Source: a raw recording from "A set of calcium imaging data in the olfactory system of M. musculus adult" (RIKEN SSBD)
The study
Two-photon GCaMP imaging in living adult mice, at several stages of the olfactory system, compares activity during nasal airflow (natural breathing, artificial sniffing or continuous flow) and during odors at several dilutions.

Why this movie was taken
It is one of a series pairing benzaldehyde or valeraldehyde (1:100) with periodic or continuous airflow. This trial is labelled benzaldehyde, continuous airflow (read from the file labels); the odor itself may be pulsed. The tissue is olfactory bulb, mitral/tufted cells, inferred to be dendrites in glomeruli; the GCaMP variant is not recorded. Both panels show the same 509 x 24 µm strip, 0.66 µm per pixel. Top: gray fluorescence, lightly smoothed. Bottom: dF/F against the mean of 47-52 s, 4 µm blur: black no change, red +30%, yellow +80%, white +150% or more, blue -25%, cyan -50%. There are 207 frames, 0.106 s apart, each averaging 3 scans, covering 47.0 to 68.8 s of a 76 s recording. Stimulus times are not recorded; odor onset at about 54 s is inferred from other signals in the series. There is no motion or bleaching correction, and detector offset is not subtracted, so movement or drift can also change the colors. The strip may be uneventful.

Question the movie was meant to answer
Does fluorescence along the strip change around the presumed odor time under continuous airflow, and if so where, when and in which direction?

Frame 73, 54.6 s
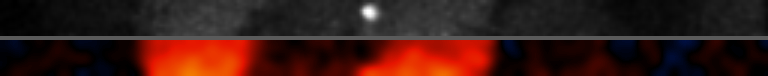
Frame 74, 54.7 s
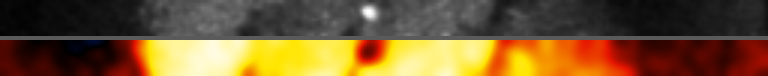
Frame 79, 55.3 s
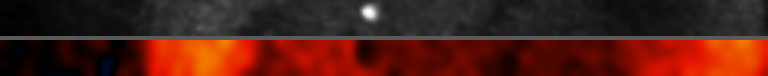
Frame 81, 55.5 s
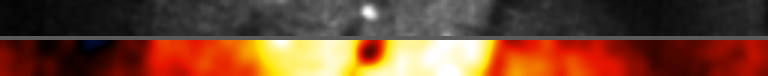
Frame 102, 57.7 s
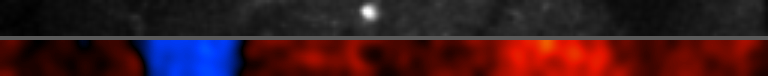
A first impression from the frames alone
An early-leading glomerulus switches to suppression while the odor train continues. Seen: this region is one of the first two to rise at 54.6 s and exceeds +100% at 54.7 s. It stays near +30-40% at 55.5 s, is close to rest by 55.7 s, and then lies below rest while all its neighbours keep firing. It is still about 25% below at 68.8 s. Known: lateral and periglomerular inhibition can silence tufts, and receptor neurons held depolarized can stop firing. Inference: its benzaldehyde receptor may be so sensitive that input fails, or strong inhibition may cut output, and falling below rest implies ongoing activity was lost. This is the strongest sign reversal in the movie, and the background does not explain it.

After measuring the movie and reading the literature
Benzaldehyde excites, then silences, an airflow-sensitive glomerulus
In three of three benzaldehyde trials, one smell-processing unit in one mouse's olfactory bulb first brightened and then dimmed below its resting level within about a second while most of its neighbors kept responding; in the one trial with rhythmic airflow it also temporarily lost most of its response to airflow.

In the olfactory bulb, each glomerulus carries one receptor type's signal to its mitral and tufted cells. The first reader noticed that one glomerulus, here A1, was among the first to respond to benzaldehyde and then fell below rest while its neighbours kept pulsing.

What cannot be tested comes first. These files show output cells only, apparently in one strip of one animal, with no receptor-axon imaging, dilution series, inhibition block or reference dye. The cause is therefore open.

The event itself is real. In 3 of 3 benzaldehyde movies A1 brightens at once and falls below rest within about a second, across all thirds of its width. Edges are fixed, movement is small, and neighbours go the other way. Averaging and the short excerpt cannot create this, although the excerpt ends before recovery in continuous flow. In 0 of 3 valeraldehyde movies does A1 reach that floor, but one shows a partial fall.

Periodic airflow adds the most interesting part, in a single movie. There A1 normally has the strongest airflow rhythm in the strip. After one large benzaldehyde response the rhythm loses about 95% of its amplitude, and it returns over about six seconds. A1 reaches a similar low level from a low baseline in continuous flow or a high one in periodic flow, compatible with an almost inactive glomerulus.

Several measurements limit the story. Small pulses remain in A1 in continuous flow and grow late in the train; spill-over from a neighbour may explain them but is not proven. A1 never leads alone. Neighbours A2 and A3 dip below rest after odor in continuous flow, and in the periodic movie A2 also falls below rest and loses its rhythm. Early onset does not predict collapse: A3 starts as early and keeps firing in continuous flow, and A1 itself starts early with valeraldehyde.

I favour failure of incoming drive, through adaptation or spike failure of receptor neurons, at about 50-55%. A1 stays low after its neighbours stop pulsing, and odor and airflow signals, which both begin in the nose, fall together. Sustained inhibition in the bulb is the main rival at about 30%. High receptor affinity and residual odor are inferences.

The kind of event is known. The nearest paper I opened, PMC8059884, shows strongly adapting glutamate input at higher concentration and suppressed output following suppressed input. PMC11908152 describes falling responses in sensitive glomeruli and favours inhibition. Receptor neurons lacking OMP can be silenced by depolarisation. What I did not find in the passages read is the loss and slow return of the airflow rhythm. The likely source paper could not be opened and its Figure 8/S8 may already plot it. The observation is solid, its cause untested, its novelty modest.

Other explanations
1. Strong inhibition within the bulb, intra- or interglomerular. For: active neighbours; PMC11908152 attributes falling responses in sensitive glomeruli to inhibition; some other glomeruli also dip after odor. Against: A1 stays low for 8 s in continuous flow after neighbours stop pulsing; PMC12236928 measured lateral suppression lasting at least 180 ms but not seconds. Long intraglomerular inhibition is not excluded. About 30%.
2. After-hyperpolarisation or intrinsic spike failure of the mitral/tufted cells. For: follows one strong burst. Against: A3 and A4 give large repeated responses without failing. About 8%.
3. Benzaldehyde acting as antagonist or inverse agonist after an initial transient. For: basal and airflow signals fall. Against: strong first excitation. About 5%.
4. Optical, motion or processing artefact. Against: fixed edges, opposite sign in neighbours, 3 of 3 repeats, loss of rhythm as well as mean, recovery in movie 82. Sub-micron to 1.6-um movement, blood absorption and focus shift cannot be excluded as small contributors. About 2%.

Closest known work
NEAREST: PMC8059884 (passages opened). Glutamate imaging at mitral/tufted dendrites: higher odor concentration turns sustained inhalation-locked input into strongly adapting input; biphasic excitation/suppression in 26 of 748 glomerulus-odor pairs; suppressed mitral/tufted calcium nearly always accompanies suppressed glutamate. Same: fast adaptation, a below-rest signal, input side favoured. Left as new, in what I read: loss and gradual return of the airflow rhythm in such a glomerulus (1 movie).
PMC11908152 (passages opened): mitral/tufted glomeruli, benzaldehyde included, rise then fall with concentration, more in sensitive glomeruli, attributed to inhibition and explicitly not to rapid adaptation. Differs: a switch within one trial here.
PMC7198493 (passages opened): receptor neurons lacking OMP are silenced by sustained depolarisation under repeated odor or mechanical stimuli. Differs: knockout; cells with OMP keep firing.
PMC6666444 (Lecoq 2009, peripheral adaptation at high concentration): tried, not openable; known by title and citation only.
PMC13116878 (passages opened): basal glomerular activity depends on airflow and receptor-neuron firing.
PMC12236928 (passages opened): early glomeruli suppress later ones; here an early one falls.
PMC5890244 (passages opened): a strong ligand gives an early excitatory transient in sister cells, then diverse responses.

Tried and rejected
- Motion or focus: mean marker shift about 1 px, peaks to about 2.5 px in benzaldehyde movies; too small for a fall across all thirds of a 65-75 um region.
- Bleaching or laser loss: neighbours rise, and A1 recovers in movie 82.
- Display scaling: gray doubles dF/F relative to colour but does not create the sign.
- Projection, averaging or excerpting: each frame averages 3 scans and my traces average the strip depth and region. This could hide single dendrites and shorten fast peaks, but not make a seconds-long fall with sharp edges. The 47-52 s baseline sets 'rest'; in periodic flow it contains airflow pulses, so the percentage drop there is exaggerated relative to continuous flow (absolute levels given). The excerpt ends at 68.8 s, so recovery in continuous flow is not seen.
- 'Complete silence' in continuous flow: rejected, pulses remain.
- Spill-over as full cause of those pulses: not settled.
- Early onset as predictor of collapse: rejected (A3 in 80-81; A1 itself with valeraldehyde).
- A1 as sole leader: rejected; tied in every movie measured.
- Sign reversal as unique to A1: rejected; A2 in movie 82 averages below rest during odor.
- Searches for the source paper failed.

